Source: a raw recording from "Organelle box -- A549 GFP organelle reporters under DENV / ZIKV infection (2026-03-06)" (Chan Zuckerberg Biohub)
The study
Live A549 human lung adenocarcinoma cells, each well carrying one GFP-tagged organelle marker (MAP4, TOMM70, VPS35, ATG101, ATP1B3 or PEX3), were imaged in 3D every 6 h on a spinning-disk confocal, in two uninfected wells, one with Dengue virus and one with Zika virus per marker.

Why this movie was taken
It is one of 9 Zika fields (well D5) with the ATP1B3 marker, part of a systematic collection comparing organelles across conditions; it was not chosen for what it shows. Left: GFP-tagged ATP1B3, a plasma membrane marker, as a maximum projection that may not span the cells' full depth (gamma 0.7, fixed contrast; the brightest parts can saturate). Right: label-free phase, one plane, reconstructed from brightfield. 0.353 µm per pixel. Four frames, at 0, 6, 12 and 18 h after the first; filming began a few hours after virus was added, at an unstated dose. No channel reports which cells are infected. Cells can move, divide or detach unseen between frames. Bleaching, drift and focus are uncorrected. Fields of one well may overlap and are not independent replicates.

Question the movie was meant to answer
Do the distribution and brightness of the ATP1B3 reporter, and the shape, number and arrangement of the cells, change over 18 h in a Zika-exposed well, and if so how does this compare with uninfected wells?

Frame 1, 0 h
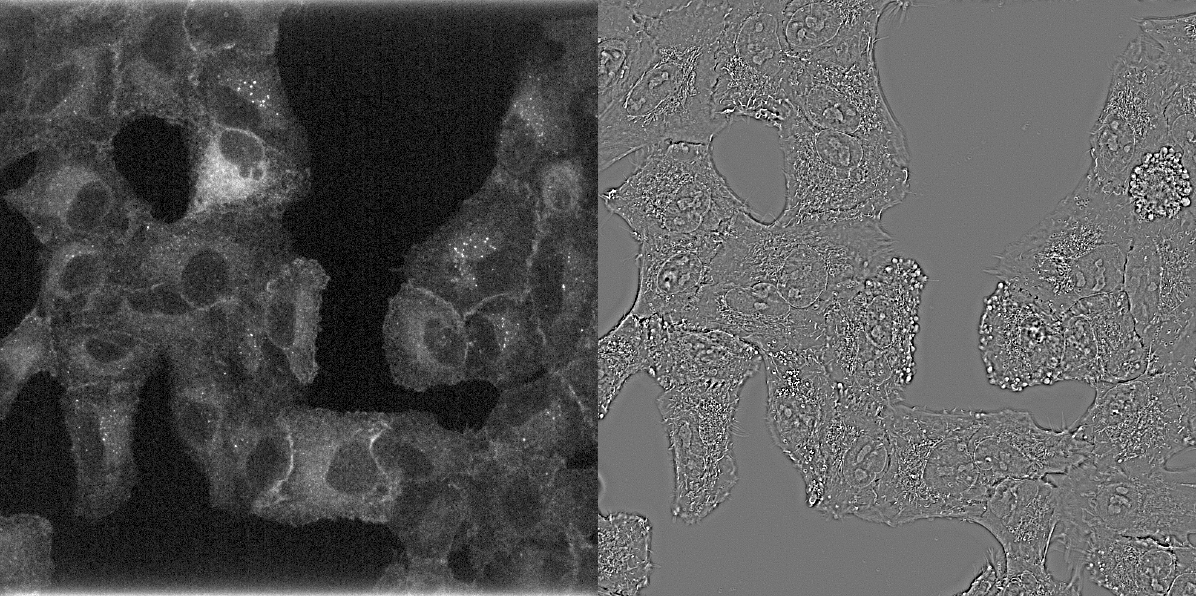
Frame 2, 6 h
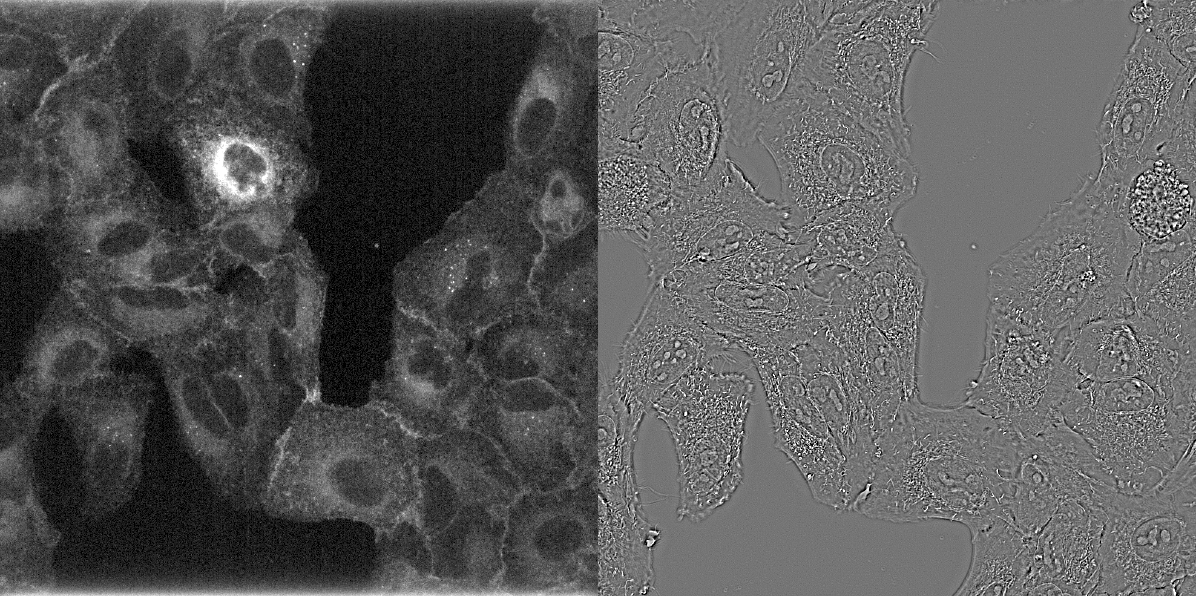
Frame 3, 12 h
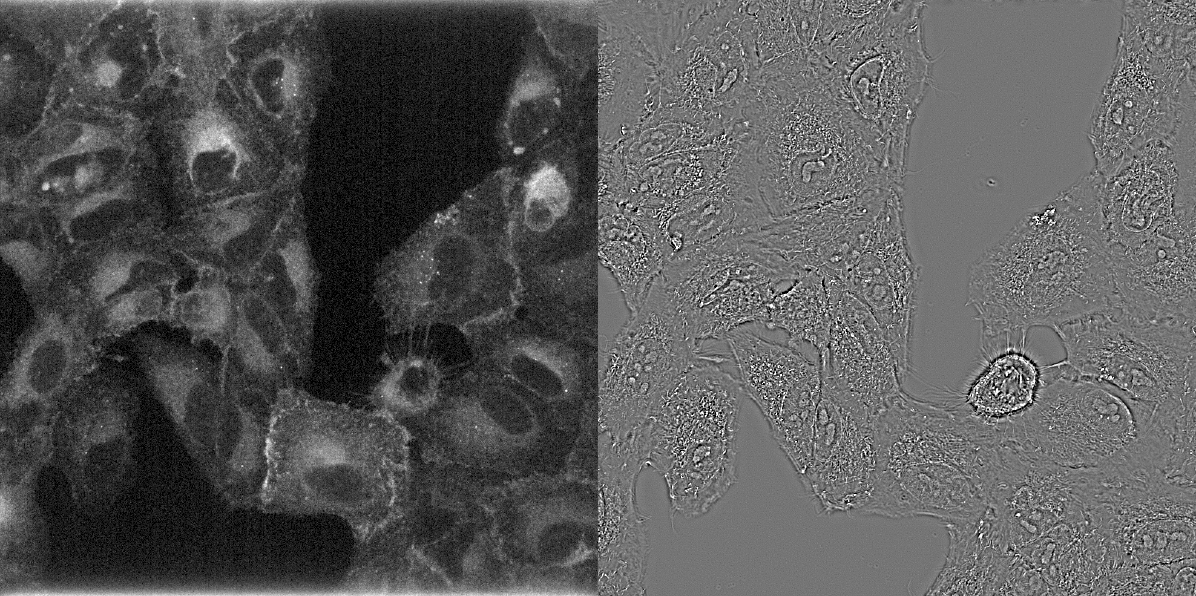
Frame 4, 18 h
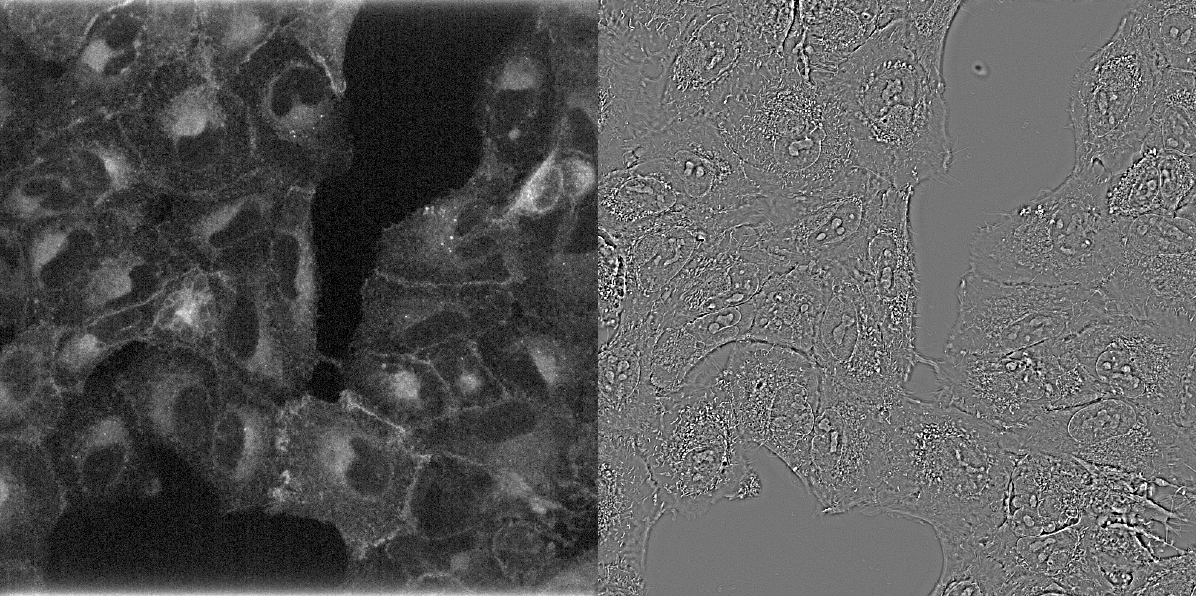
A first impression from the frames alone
ATP1B3 gathers into one-sided juxtanuclear pools in a growing share of cells. In the frames, a mostly diffuse reporter becomes compact pools, each on one side of a nucleus and several in a nuclear concavity. The counts in the earlier notes rise from about 5 to 27 here and stay at 4–8 at the end in uninfected fields. Zika is known to compact ER beside a bent nucleus, so ER or ER-Golgi crowding by infection is a reasonable inference. Golgi retention of the reporter or thicker central cytoplasm remain possible. The effect rests on one Zika well, and the dimmer surround makes the pools stand out more.

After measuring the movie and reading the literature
Membrane-pump reporter gathers beside nuclei after flavivirus exposure
In two fields of lung cells exposed to Zika virus and one exposed to dengue virus, compact bright patches of a tagged sodium-pump subunit beside the nucleus rose from 0–1 to 9–15 per field over 18 hours, but stayed at 0–1 in three uninfected fields; the likely but untested cause is the known bundling of internal membranes by these viruses.

Not testable here: which cells are infected, whether the pools are ER or Golgi, cell thickness, and repeat virus wells. The cause is therefore inferred.

ATP1B3 is a sodium-pump subunit, made in the ER and shipped to the surface. Its GFP reporter shows cell edges and a diffuse internal haze. In the Zika field this haze changes: by 12 h, and more at 18 h, many cells carry one compact patch against one side of the nucleus, sometimes in a dent.

Pools more than 2.4 times brighter than their surround go from 0 to 15 in this field, 1 to 9 in a second field of the same well, and 1 to 15 in a dengue field. In three uninfected fields from two wells they end at 0, 1 and 1. Looser thresholds narrow the gap, to 25, 23, 25 against 11, 11, 17. At 18 h, 36/40, 29/43 and 40/48 candidate nuclei have a spot above twice their ring, against 17/57, 12/57 and 16/56 in controls.

Several results pull the other way. The second Zika field's rise in median contrast is not resolved, and is absent on a tight ring. My shuffled eye scores overlap: 8, 3, 6 of 12 against 0, 2, 4. One control field has many soft pools. Pools in exposed wells are no brighter than the brightest central cytoplasm in controls; much of the difference is a dimmer surround. The change is best called concentration against a dim background.

The likeliest cause is the known flavivirus habit of drawing ER into one compartment beside the nucleus. Live ER imaging shows compartments of 50–300 µm², rising from 16 h, with thinner ER elsewhere, for Zika and dengue; pools here have median areas of 69–88 µm². In A549, about 80% of Zika-infected cells have one-sided replication vesicles by 24 h. Golgi retention may contribute. A maximum projection can exaggerate thick cell centres and may explain the soft pools in controls. Thickness is a weaker account of the difference, since coverage and the one-sidedness of phase granules do not separate the groups, but only 3D data would exclude it.

No paper accompanies the record, and I found no report of ATP1B3 in this compartment. What is new is the reporter, in one well per virus; the event is known. Surface labelling with ER, Golgi and NS3 stains in replicate wells would show whether infection diverts pump supply.

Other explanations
1. Golgi or secretory-pathway retention of the reporter as the main cause, about 0.14. For: juxtanuclear place; diffuse signal fails to grow as it does in controls. Against: pools are broad and smooth; edge lines persist at 18 h; Golgi in Zika-infected cells is described as dispersed on or in the compartment (PMC13517270). May coexist with the lead.

2. Thicker central cytoplasm, rounding or crowding, about 0.08. For: a maximum projection cannot remove depth, and mock cells have soft pools in the same place. Against: controls reach similar or higher coverage without the rise (0.86, 0.98, 0.87 against 0.86, 0.86, 0.90); one-sidedness of phase granularity at 18 h does not separate the groups (1.72, 1.79, 1.66 against 1.67, 1.67, 1.90), so granular cytoplasm is not more lopsided in exposed cells. This is only a weak proxy for thickness, and GFP tracks phase granularity moderately in every field (r about 0.4–0.6).

3. Well-to-well, reporter-line, bleaching or focus differences, about 0.06. For: one well per virus; controls brighten more over time. Against: both virus wells agree, both control wells agree, 0 h counts are equal, and defocus would lower contrast.

4. Virus-specific recruitment of the sodium pump, about 0.02. No evidence beyond co-location.

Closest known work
Nearest: PMC13288479 (opened), West Nile and Zika in A549. Replication vesicles cluster on one side of the nucleus, at the MTOC, in about 80% of Zika-infected A549 by 24 h; the abstract says modified ER clusters too. Same cell line, geometry and timing. Differs: fixed cells, viral and ER labels, no ATP1B3; I saw no dengue data in the passages read.

PMC10754076 (opened): live ER concentrating in perinuclear compartments while the network thins, Zika and dengue. Differs: ER reporter.

PMC7708840 (opened): dense central-ER crescent in Zika-infected U87 at 48 h. Differs: cell type, ER reporters.

PMC13517270 (opened) and PMC8699624 (opened): juxtanuclear toroidal Zika compartment with ER, Golgi and centrosome. Differs: no surface-protein reporter.

PMC7363852 (opened): sodium-pump inhibitors block Zika; the passages retrieved show no relocation of ATP1B3.

PMC6609633, PMC6521869 (not opened; abstracts) and PMC9456234 (not opened; abstract): only loosely linked, via the ER membrane complex.

Left as new: the ATP1B3 reporter showing this pattern live. The compartment is known.

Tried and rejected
First blob detector: its mask took in out-of-focus background and it counted membrane edges; its lowest threshold did not separate conditions, while its 2.0 threshold did (20, 12, 15 against 1, 2, 0 at 18 h). Replaced by nucleus-centred contrast and shape-filtered pools. The pooled cell-level p value is not used: cells share wells. Absolute brightening of pools over controls was tested and not found. Greater one-sidedness of phase granularity was tested and not found.

Could processing cause it? The maximum projection could create or exaggerate a central bright patch where a cell is thick, and the soft pools in mock cells may be just that. It treats all wells alike, so it does not by itself explain the exposed/control split, but a change in cell height could. Gamma was undone before measuring; no averaging was applied; saturation is small. Top and bottom illumination bands were mostly cut out. Movies were chosen from a list I was given, 6 of 10 seen.

